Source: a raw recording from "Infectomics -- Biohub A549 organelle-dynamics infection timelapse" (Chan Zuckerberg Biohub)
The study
Live A549 human lung adenocarcinoma cells carrying fluorescent reporters are imaged in 3D over time on Mantis, a combined label-free and light-sheet microscope, uninfected or infected with virus. With this marker, the archive holds 45 dengue fields (five wells) and 9 uninfected fields (one well).

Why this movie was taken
It is one field of well B4, dengue virus at MOI 5, from a collection pairing organelle markers with label-free imaging; it was not chosen for what it shows. Left panel: green, SEC61B (endoplasmic reticulum); magenta, pAL40, a viral infection reporter. From general knowledge, not the record, such sensors are anchored in the endoplasmic reticulum and move to the nucleus once cut by the viral protease. Right panel: label-free phase of the same field, one plane. 67 frames, 30 min apart, 3 to 36 h after infection (taking the archive's time as the first frame); 0.227 µm per pixel. Fluorescence is a projection that may not span the whole cell depth, shown with gamma 0.7 and fixed contrast; bright parts can saturate. Bleaching, drift and focus are uncorrected. Fields of one well may overlap.

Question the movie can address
Do the reporter, the endoplasmic reticulum and the cells' shape change over this period, and if so when and in which cells?

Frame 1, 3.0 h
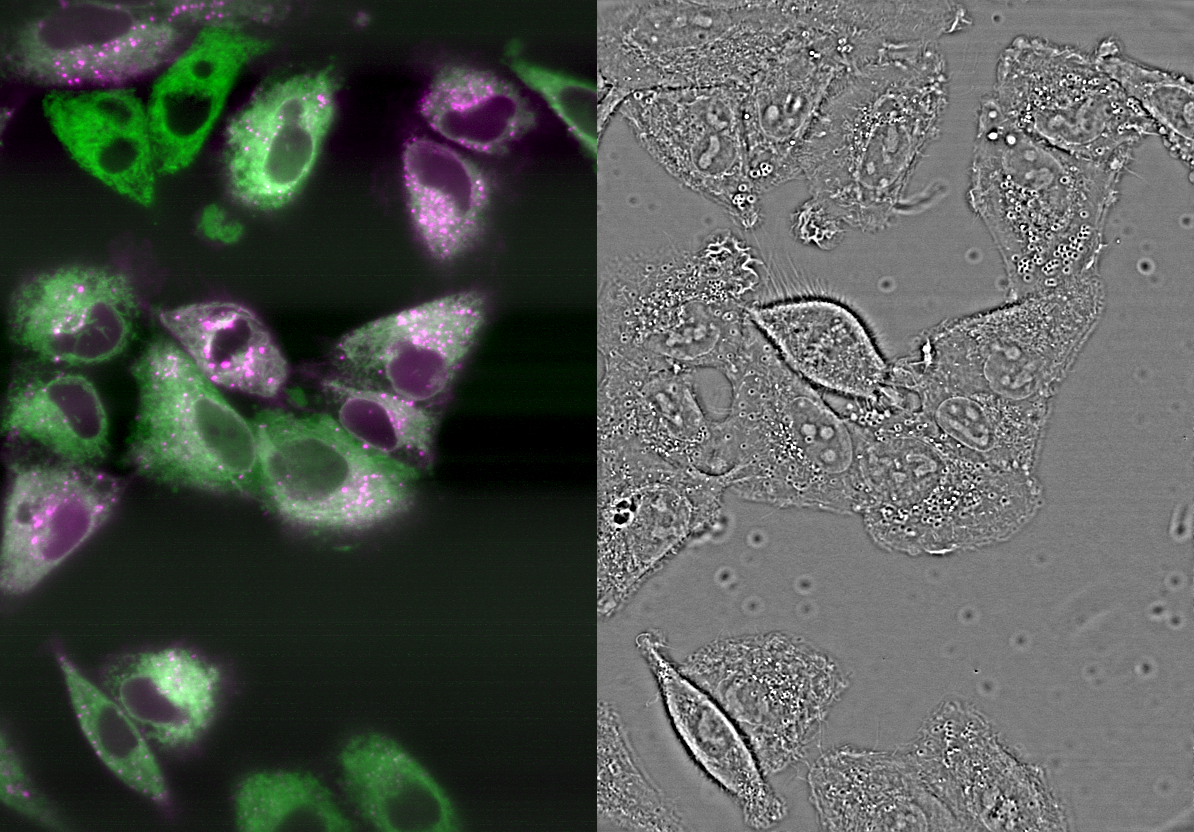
These A549 cells carry their own baseline for the infection. SEC61B, a subunit of the translocon that threads new proteins into the endoplasmic reticulum, marks the membrane system that dengue needs: in other work, the virus translates its polyprotein there, cuts it with NS2B-NS3 protease and folds the membrane into replication sites. If pAL40 works as such sensors usually do, that protease should free it from the ER to enter the nucleus, so the test is nuclear gain against cytoplasmic loss, cell by cell.

At 3 h the ER looks orderly. SEC61B forms a fine mesh thinning toward the cell edges and a rim around each nucleus, with folds of nuclear envelope crossing one nucleus at the left of the central cluster. pAL40 varies widely: two neighbouring SEC61B-rich cells show almost none and could hardly report infection, while others hold it across the ER and in bright puncta, possibly lysosomes or aggregates. Several nuclei already contain a dim haze of reporter, but none clearly outshines its cytoplasm. This early, that is more likely leak or out-of-focus signal than cleavage.

Most cells are spread flat, with clear nucleoli and many vesicles or droplets in phase; a few are thicker and spindle-shaped, so that shape alone cannot be taken as viral damage.

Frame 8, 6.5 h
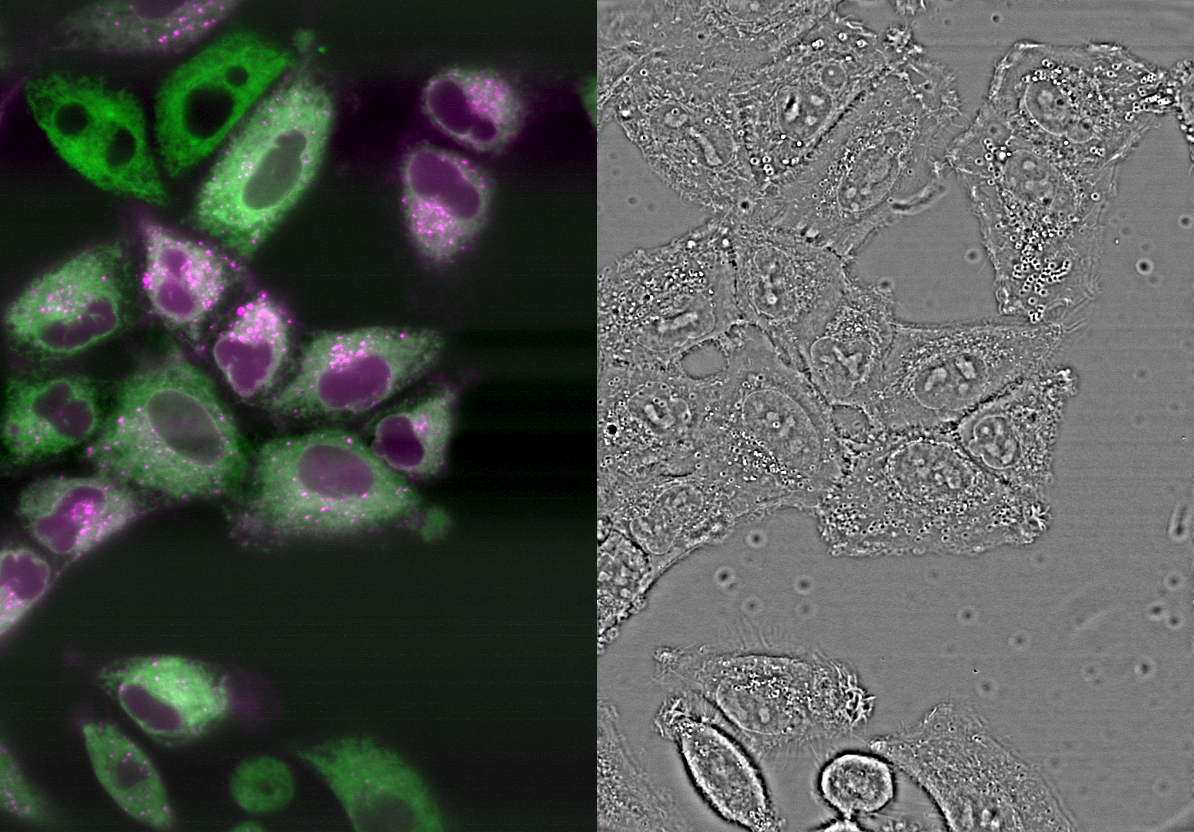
The cells are still growing and dividing, with no clear sign of viral protease activity yet. The thick spindle-shaped cell in the central cluster was evidently in mitosis at 3 h, which sharpens my earlier reading of that shape: by 3.5 h it is two daughters, which then flatten and rejoin their neighbours. A cell at the left edge rounds up by 5 h and is two cells by 5.5 h. At the bottom, another has just become two small round bodies, probably a third division.

Both central daughters inherit SEC61B-labelled ER and pAL40 puncta and rebuild lobed nuclei with a fresh ER rim. Their nuclear pAL40 haze probably reflects reporter trapped as the envelope re-formed, or a soluble pool, rather than cleavage. The broad undivided cell below them gains slight nuclear haze, worth following, but its cytoplasm has not emptied. The two SEC61B-rich cells remain almost free of pAL40, and the ER elsewhere keeps its mesh.

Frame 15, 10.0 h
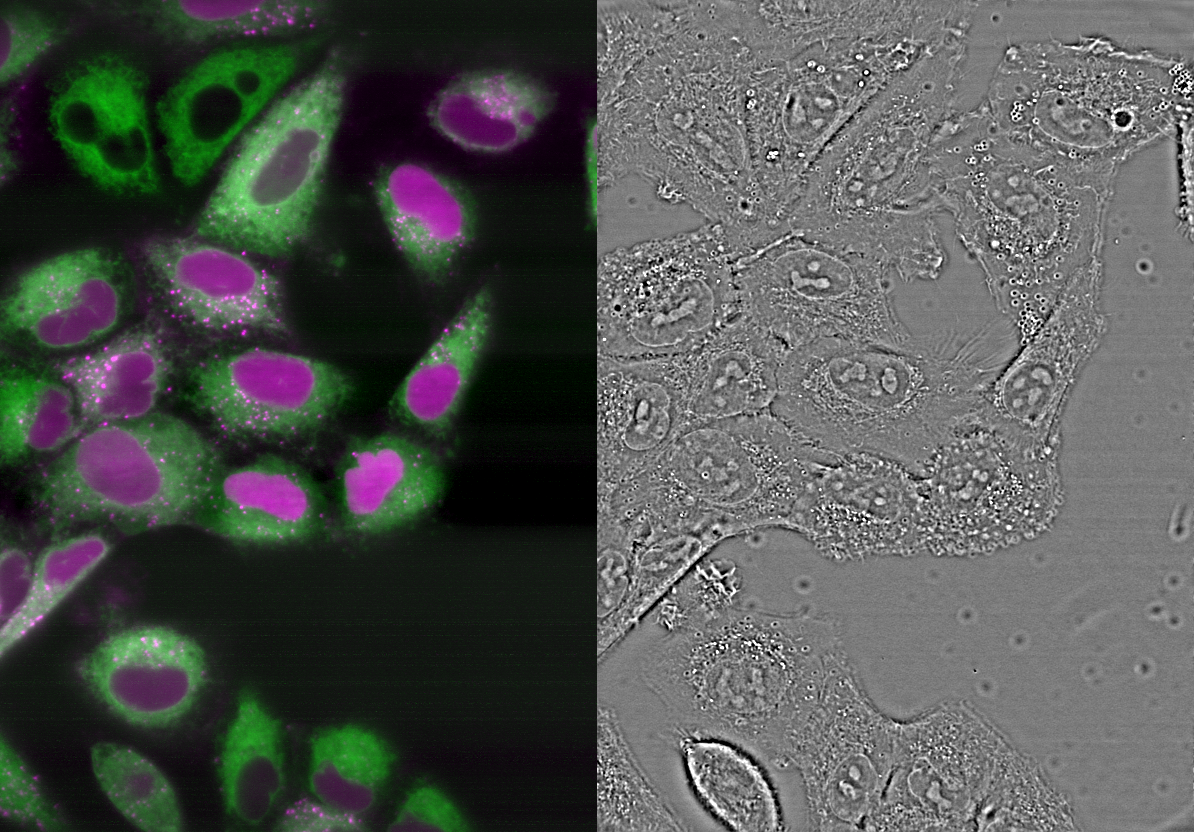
PAL40 is now moving into the nucleus, the first convincing sign of viral protease activity here. From about 8 h, nuclear pAL40 climbs steadily in several central cells and in the lower cell of the upper-right pair, while their cytoplasm loses reporter and is left mostly SEC61B. That paired gain and loss fits cutting of an ER-anchored sensor and import of the freed part.

The broad cell I flagged rounds up at 7.5 h and is two daughters by 8 h, whose nuclei become among the brightest by 10 h. Trapping at envelope re-formation could give them a head start, but not the continued rise, nor the gain in undivided neighbours. My earlier reading of haze as leak may therefore have missed the onset in some cells.

The response is uneven, probably reflecting infection timing, viral load and reporter level: the elongated SEC61B-rich cell barely changes. The ER mesh shows no clear remodelling, and another probable division at the bottom shows that cells still cycle.

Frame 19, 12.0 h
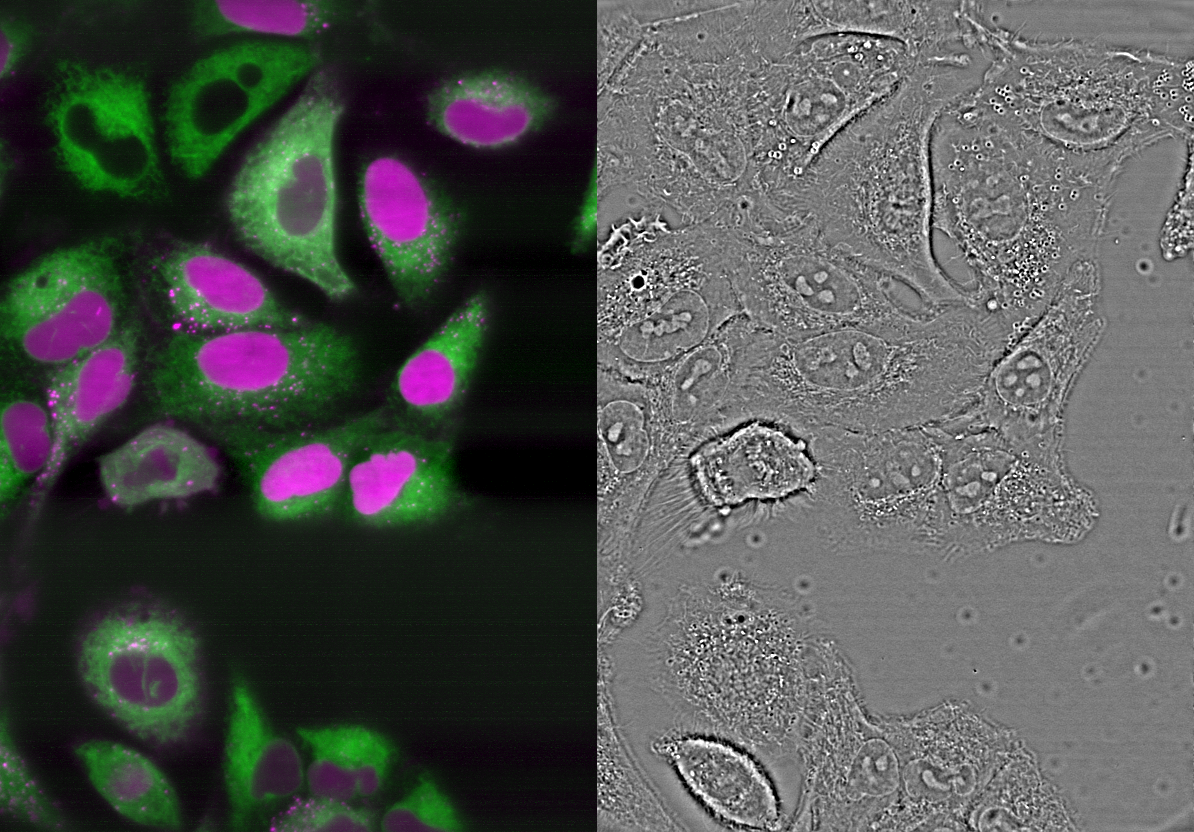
The viral protease signal keeps building, and infected cells can apparently still enter mitosis. Nuclear pAL40 rises gradually in the central cells and the upper-right cells, while their cytoplasm becomes mostly SEC61B. The two daughters born at 8 h still have the brightest nuclei, but their gain is slowing, probably because little uncut reporter is left in their cytoplasm. Many cytoplasmic puncta persist, though they are starting to thin out, so that pool is probably cleaved or released less readily than the ER pool.

The large cell just left of those daughters gains nuclear pAL40 until 11.5 h, then by 12 h contracts into a thick body with retraction fibres. Its reporter is now spread through the cell around a central zone poor in SEC61B. Nuclear envelope breakdown at mitotic entry would explain this best, so the nuclear loss is not reversed cleavage; early death is less likely but possible. The isolated cell below has a new SEC61B fold across its nucleus and less distinct nucleoli, perhaps prophase.

The elongated cell changes outline but keeps pAL40 in its ER, and the ER elsewhere shows no clear remodelling.

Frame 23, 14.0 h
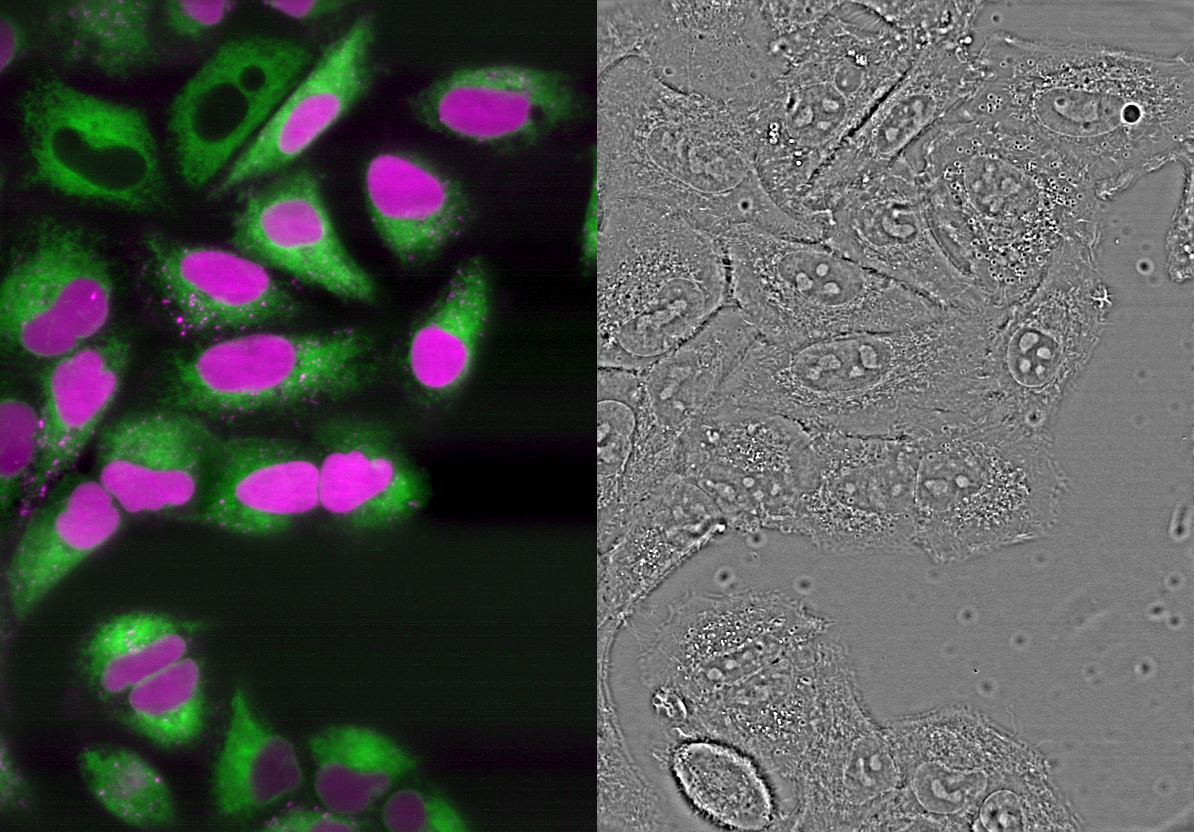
Three reporter-positive cells complete division, so pAL40 cleavage, where present, is not blocking the cell cycle. The contracted cell at 12 h was indeed mitotic, not dying: by 12.5 h it is two daughters, whose nuclei quickly refill with pAL40 and keep brightening. The isolated cell below, suspected of prophase, is pinched in two at 12.5 h.

The most telling is the elongated cell that had kept pAL40 in its ER. It rounds up at 12.5 h with reporter spread throughout, becomes two daughters by 13 h, and by 14 h their nuclei are bright while their cytoplasm is mostly SEC61B. Cleavage probably contributes, since the shift continues after the nuclei re-form, but mitosis may also redistribute a soluble pool, so onset is less certain here than in undivided neighbours, some of which also gain nuclear pAL40.

The two pAL40-poor cells remain uninformative. The thick lens-shaped cell at the bottom stays thick without dividing, possibly delayed or stressed. Interphase ER shows no clear remodelling.

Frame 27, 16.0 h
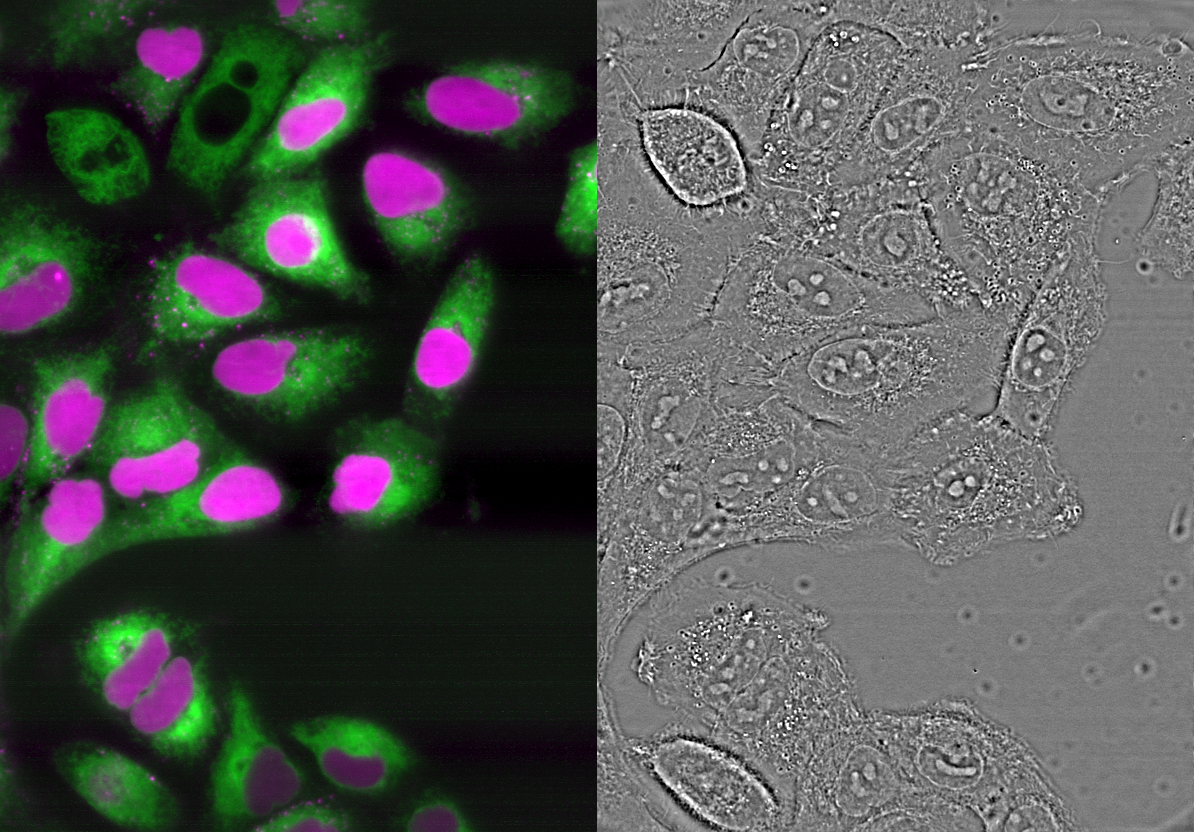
Nuclear pAL40 is levelling off in some undivided central cells but still climbing in recent daughters, while the first possible ER change appears in the two daughters born at 13 h. In both, SEC61B brightens around the nucleus, most clearly in the triangular daughter. There a dense cap builds on one side from 15 h as the nucleus gains pAL40 and rounds up. Dengue gathers ER membrane near the nucleus in other work, but ER crowding in a small, thick post-mitotic cell would look similar, and its overlap with pAL40 may be nuclear glow or uncut reporter.

One pAL40-poor cell folds its nuclear region at 15.5 h, then contracts into a thick, retracted body by 16 h, with SEC61B crowding an irregular central gap. Earlier divisions make mitotic entry likely, though death remains possible.

The daughters with touching nuclei crawl apart, so infected cells remain motile. Lower cells keep dimmer nuclei, yet even there the nucleus outshines its cytoplasm a few-fold, except in the lens-shaped cell, which favours less reporter over absent cleavage. The lens-shaped cell lengthens but remains thick and undivided, making a simple mitotic delay less likely.

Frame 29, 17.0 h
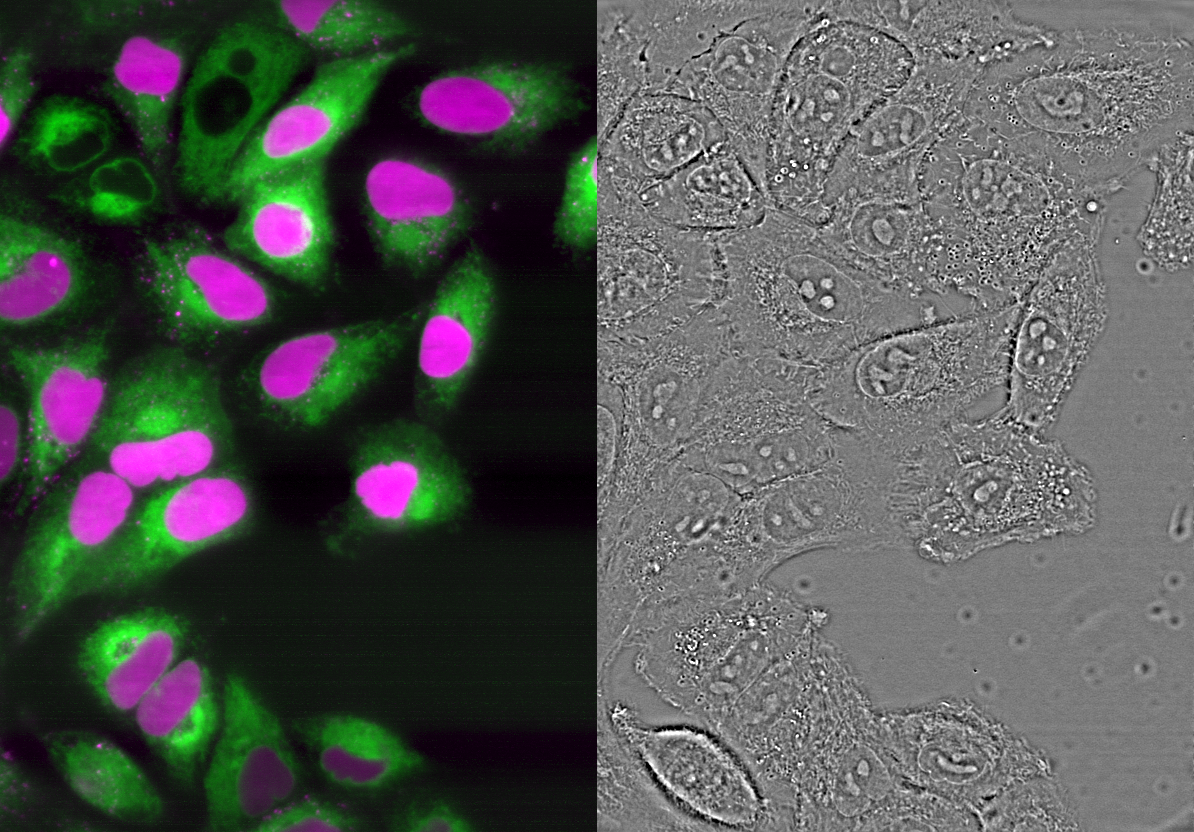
The pAL40-poor cell was in mitosis, not dying. By 16.5 h it is two rounded daughters, each with SEC61B-labelled ER wrapped around a dark zone that is probably condensed chromatin. By 17 h both spread, show nucleoli again and have a sharp ER rim, as expected once ER membrane has re-formed the nuclear envelope. Their nuclei stay dark for pAL40, as they would with almost no reporter to cut or trap, so their infection status remains unknown.

Each daughter also packs ER into a dense cap beside its nucleus, on the side away from its sister. Within half an hour of division this is probably ordinary post-mitotic ER organisation, which weakens dengue as the explanation for the triangular daughter's cap, although that one has now lasted about two hours. The rightmost cell of the lower central group also concentrates ER beside its indented nucleus, and this one is worth following.

Elsewhere pAL40 changes little. Central cells spread into the gap below, so the sheet remains motile; the lens-shaped cell stays thick.

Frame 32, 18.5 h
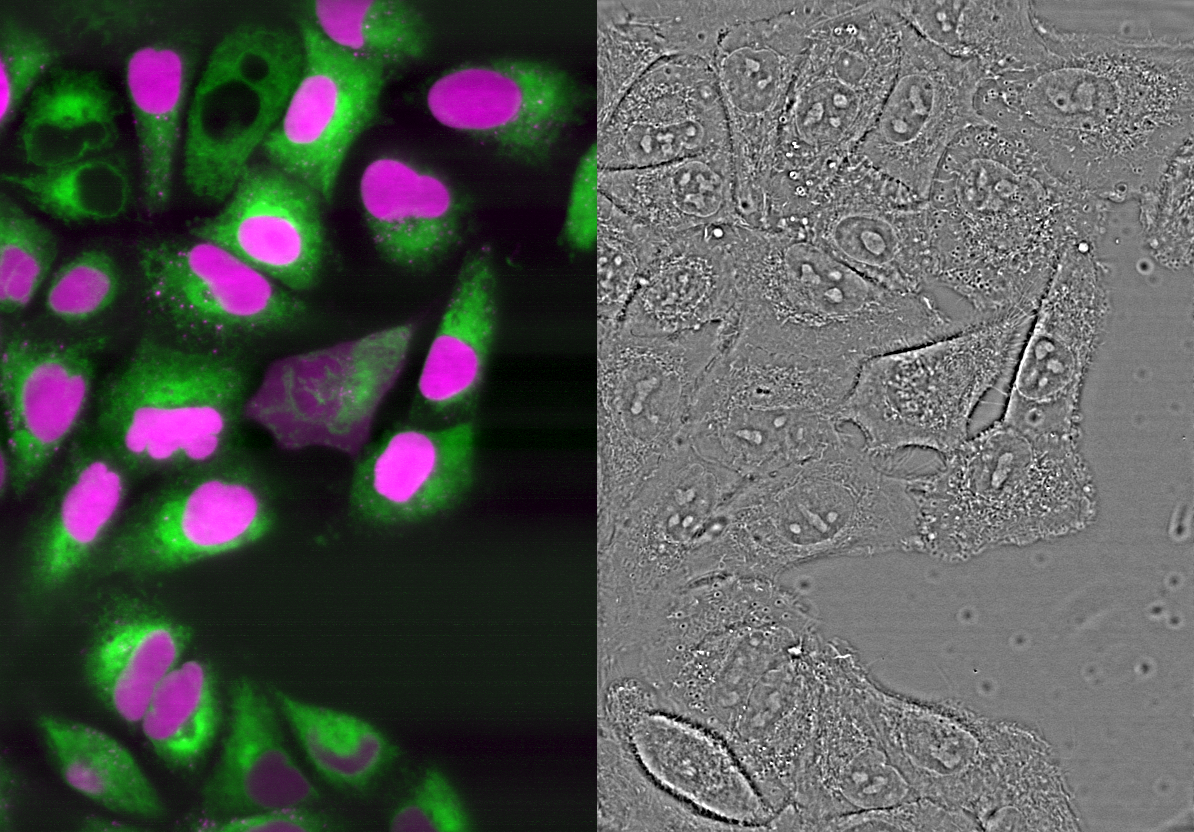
Two more infected cells enter mitosis, and together they show that the nuclear pAL40 is a mobile pool. By 18.5 h the spindle-tapered cell right of centre has lost its nuclear outline and pulled in its margins. Its pAL40 now spreads out to the cell edge, including areas poor in SEC61B, as expected if cut reporter floats free of the ER after nuclear envelope breakdown. Mitotic entry is likely, though death is not yet excluded.

The left-edge cell folds its nuclear region at 17.5 h, rounds and pinches at 18 h, and is two daughters with pAL40-filled nuclei by 18.5 h, so re-import is fast.

The triangular daughter's ER cap broadens as it spreads, further favouring post-mitotic crowding over dengue. In the flagged lower cell, however, the nucleus now curves around a SEC61B-rich pocket without any division, which remains a possible viral effect. The lens-shaped cell gathers pAL40 in one small patch, perhaps late nuclear accumulation.

